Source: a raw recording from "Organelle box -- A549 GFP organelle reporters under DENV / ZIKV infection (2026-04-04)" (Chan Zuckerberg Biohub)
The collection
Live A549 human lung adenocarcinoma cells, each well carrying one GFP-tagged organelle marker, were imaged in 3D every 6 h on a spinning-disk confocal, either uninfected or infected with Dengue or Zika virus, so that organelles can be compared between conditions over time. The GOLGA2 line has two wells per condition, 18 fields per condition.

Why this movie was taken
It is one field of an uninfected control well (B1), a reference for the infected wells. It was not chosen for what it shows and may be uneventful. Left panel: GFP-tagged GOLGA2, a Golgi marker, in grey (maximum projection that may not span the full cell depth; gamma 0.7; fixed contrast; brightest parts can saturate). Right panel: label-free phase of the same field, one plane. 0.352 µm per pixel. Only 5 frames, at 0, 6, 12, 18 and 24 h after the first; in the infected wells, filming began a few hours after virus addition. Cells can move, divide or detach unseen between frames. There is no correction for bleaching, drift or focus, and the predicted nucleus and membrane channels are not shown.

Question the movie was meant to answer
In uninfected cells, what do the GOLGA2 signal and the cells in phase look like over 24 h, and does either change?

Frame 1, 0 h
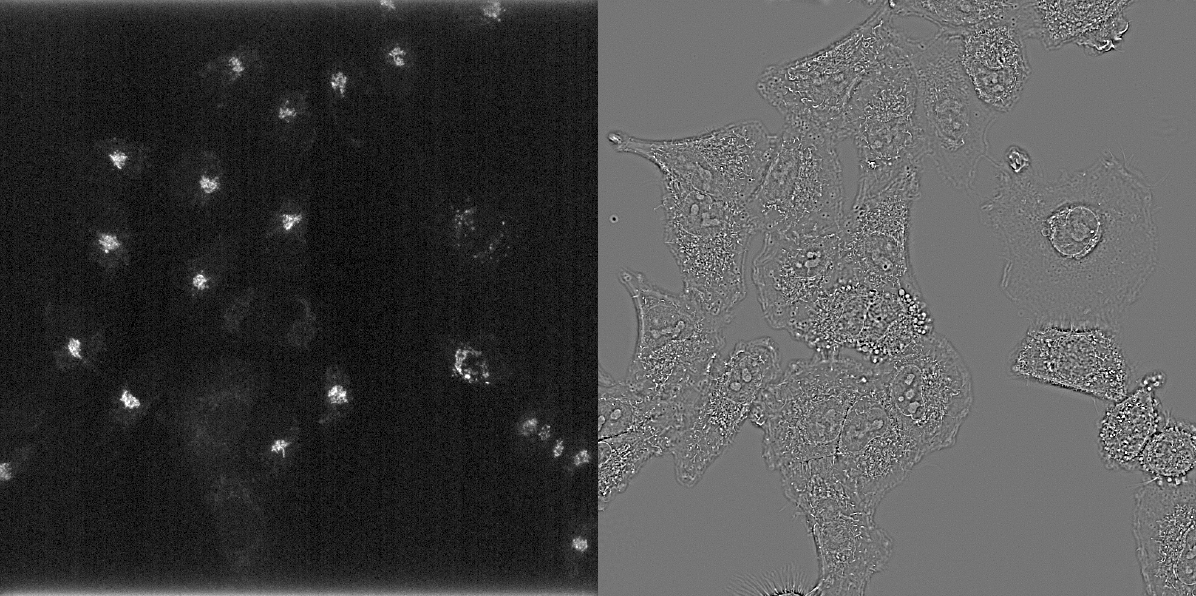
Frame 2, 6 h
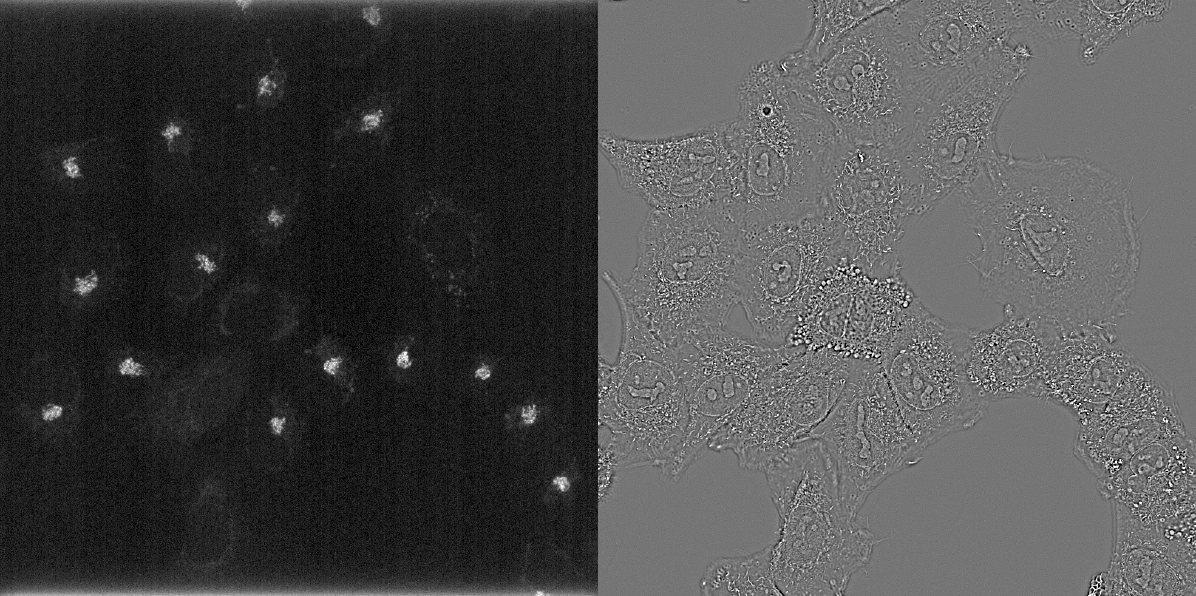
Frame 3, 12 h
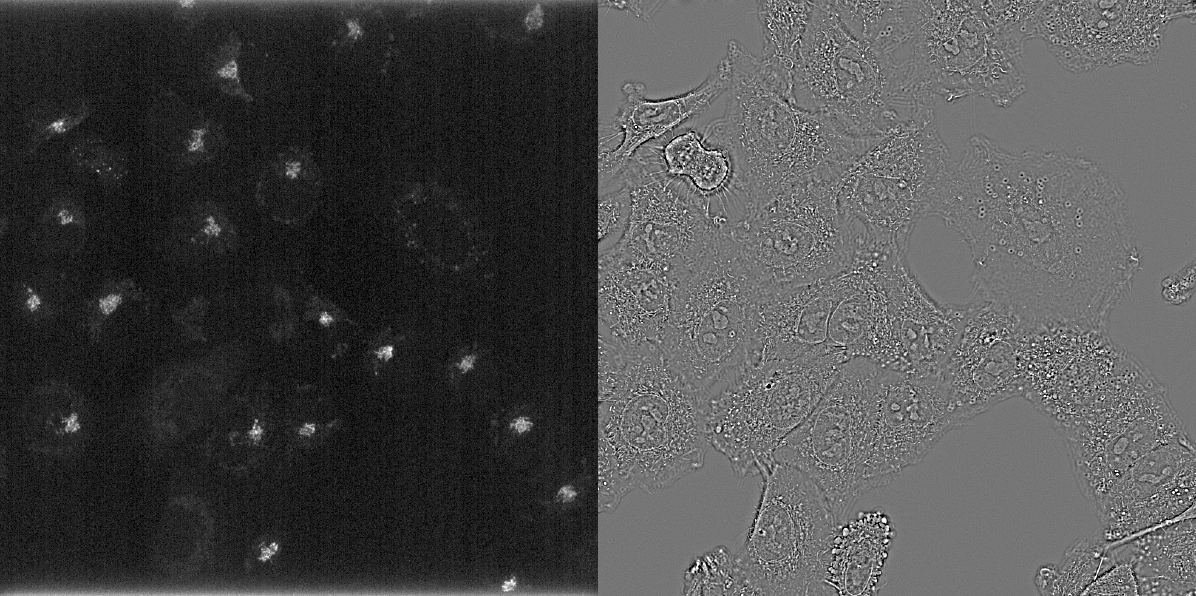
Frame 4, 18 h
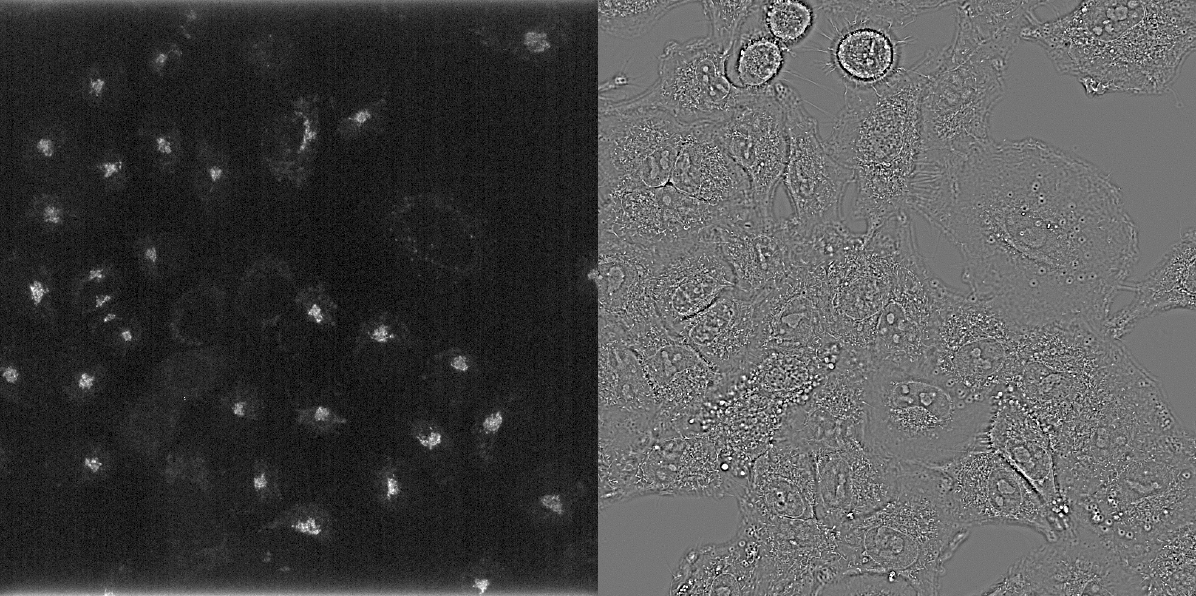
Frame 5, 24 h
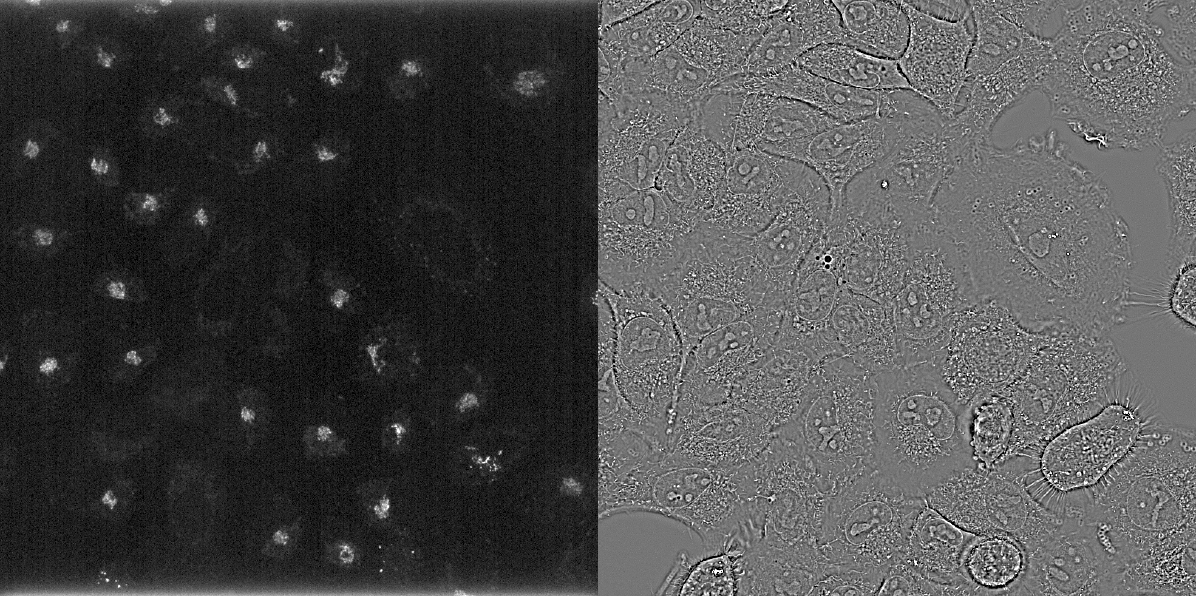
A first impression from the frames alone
One cell keeps a scattered GOLGA2 pattern for 24 h without any visible division while its neighbours keep compact Golgi. Seen: GOLGA2 is in separate perinuclear puncta in all five frames. The cell stays in place, is never seen rounded, and spreads further. Its nucleus goes from a round, sharply outlined body at 0 h to a flatter oval from 6 h, and vacuole-like bodies are prominent from 12 h. Established: mitotic dispersal is normally reversed soon after division, so persistence across every frame does not fit an ordinary mitosis. Inference: this may be a senescent, polyploid or mitotic-slippage cell. It is a virus-free look-alike for a virus-altered Golgi.

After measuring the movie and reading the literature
Giant flat uninfected cell with a scattered Golgi
One unusually large, flat, uninfected lung cancer cell shows its Golgi marker as weak specks around the nucleus in all five pictures over 24 hours, but the specks also fade, and these images cannot tell why.

What the images cannot test comes first: no full stack, DNA, senescence, microtubule or second Golgi marker is available, so the cause is open. What follows is one cell in five frames.

The scattering is real. In 5 of 5 frames GOLGA2 appears as separate spots around the nucleus, 17-28 objects against 0 in 74 of 75 dark null regions (a lenient null), and 7-19 by a stricter filter against 0-1 at hazy sites. Its signal spreads over 7-16 µm, against about 2 µm in bright neighbours, a set that favours compact Golgi. One cell with a broad lamella stays at one site, so a completed division is unlikely; slippage between frames is not excluded. A neighbour with scattered signal at 0 h is replaced by compact Golgi by 6 h, as expected of a transient dispersal, identity inferred.

The first reading needs narrowing. The pattern is not simply kept: spot signal falls 8.5-fold. A few compact neighbours fall 3-fold by the same filter and the neighbour median 1.7-fold by another, so bleaching or focus may explain part. By 24 h the target is nearly a faint ring, with only 3 objects by one filter. The ring widens (177 to 561 µm²) as the tall central body flattens. Spreading is +18%, within tracing error. Not all neighbours are compact; several cells here and elsewhere show haze only, and weak labelling probably contributes to the target's look.

Data handling matters. A maximum projection cannot create a 20 µm scatter in so flat a cell, but it may miss a compact Golgi outside its depth. Downsizing and the black point may hide thin links, so a loose ribbon could look like separate spots. Six-hourly frames can hide events.

Repeats are thin: 1 partial match in 3 other uninfected movies, a two-nucleus giant cell with 3-5 spots in three frames. A two-nucleus ring in a Zika-well field is mostly haze. No frequency was measured and no general claim about giant cells is made.

The best reading is an abnormal giant cell with a dispersed Golgi, perhaps polyploid or senescent; stress would look the same. The nearest opened paper shows GM130 dispersed in senescent fibroblasts (PMC4661525). Giant A549 cells are known under drug, but untreated cultures lacked significant polynucleated giants (PMC6199859), and untreated cultures of other lines contain some fragmented Golgi (PMC5429768). The record does not mention it. What is left is a caution: in this one control cell, scattered GOLGA2 occurs without added virus, so shape alone is not evidence of infection.

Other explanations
1. Weak reporter: low GFP-GOLGA2 plus perinuclear haze makes a loose Golgi look like sparse dots. For: haze-only cells in this and other fields; target haze (39 to 25) lies within theirs (18-55); fading ends near haze. Against: 7-19 spots against 0-1, and low expression alone should leave one dim compact body. About 20% as the whole explanation; likely a contributor.
2. Compact Golgi outside the projected depth. For: the projection may not span the cell; the central body was tall at 0 h. Against: later very flat, neighbours' Golgi are captured, no blurred blob over the nucleus. About 7%; untested without the stack.
3. Ordinary mitosis or just after. For: 6 h gaps; a neighbour's scattered Golgi at 0 h is replaced by compact ones at that site by 6 h (identity inferred). Against: spread at 0 h, one cell throughout, five dispersed frames. About 3%. Slippage before or between frames is not excluded and belongs to the leading reading.
4. Stress, DNA damage or slow decline dispersing the Golgi. For: vacuole-like bodies and fading. Against: intact lamella, no blebbing at 24 h. About 20%, overlapping the leading reading.
5. Bleaching or focus: cannot scatter the signal, but with the 3-fold same-filter fall in compact neighbours may explain much of the fading.

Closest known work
Nearest opened: PMC4661525 (passages): GM130 (encoded by GOLGA2) is compact in young and dispersed in old senescent TIG-1 fibroblasts. Same: dispersed cis-Golgi. Differs: fixed fibroblasts, populations, senescence tested. Left as new: only live 24 h, 6-hourly follow-up of one untreated giant A549 cell.
PMC6199859 (opened, passages): staurosporine makes A549 flat, giant, polyploid and non-dividing. Same: line and shape. Differs: drug-induced; no Golgi passage returned; significant polynucleated giants not seen in untreated cultures, which speaks against common spontaneous giants.
PMC5429768 (opened, passages): untreated HeLa, COS7, WI-38 have >70% intact Golgi, under 5% fully fragmented (attributed to mitosis), the rest partly fragmented. Same: baseline heterogeneity by GM130. Differs: snapshots, not A549.
Not opened, abstracts only: PMC10406903 (docetaxel giants in A549/H1299); PMC4595774 (DNA damage fragments Golgi via GOLPH3); PMC8648732 (Golgi stress in Dengue/Zika infection, GM130 marker).

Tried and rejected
Total fluorescence in a 65 px disc: depends on background choice (82k to 75k; 129k to 93k), so loss of total protein is not shown; both fall less than the spot signal, which fits dispersal into haze as well as loss. A check's own spot filter leaves only 3 objects at 24 h (15, 16, 9, 7, 3), weaker than a check's 19. Nuclear area from phase: outline incomplete at 12-24 h. One of four hand-placed compact-Golgi positives missed its cell (6 h, 0 spots); the other three found 1-3 large objects. Cell frequency was not counted.

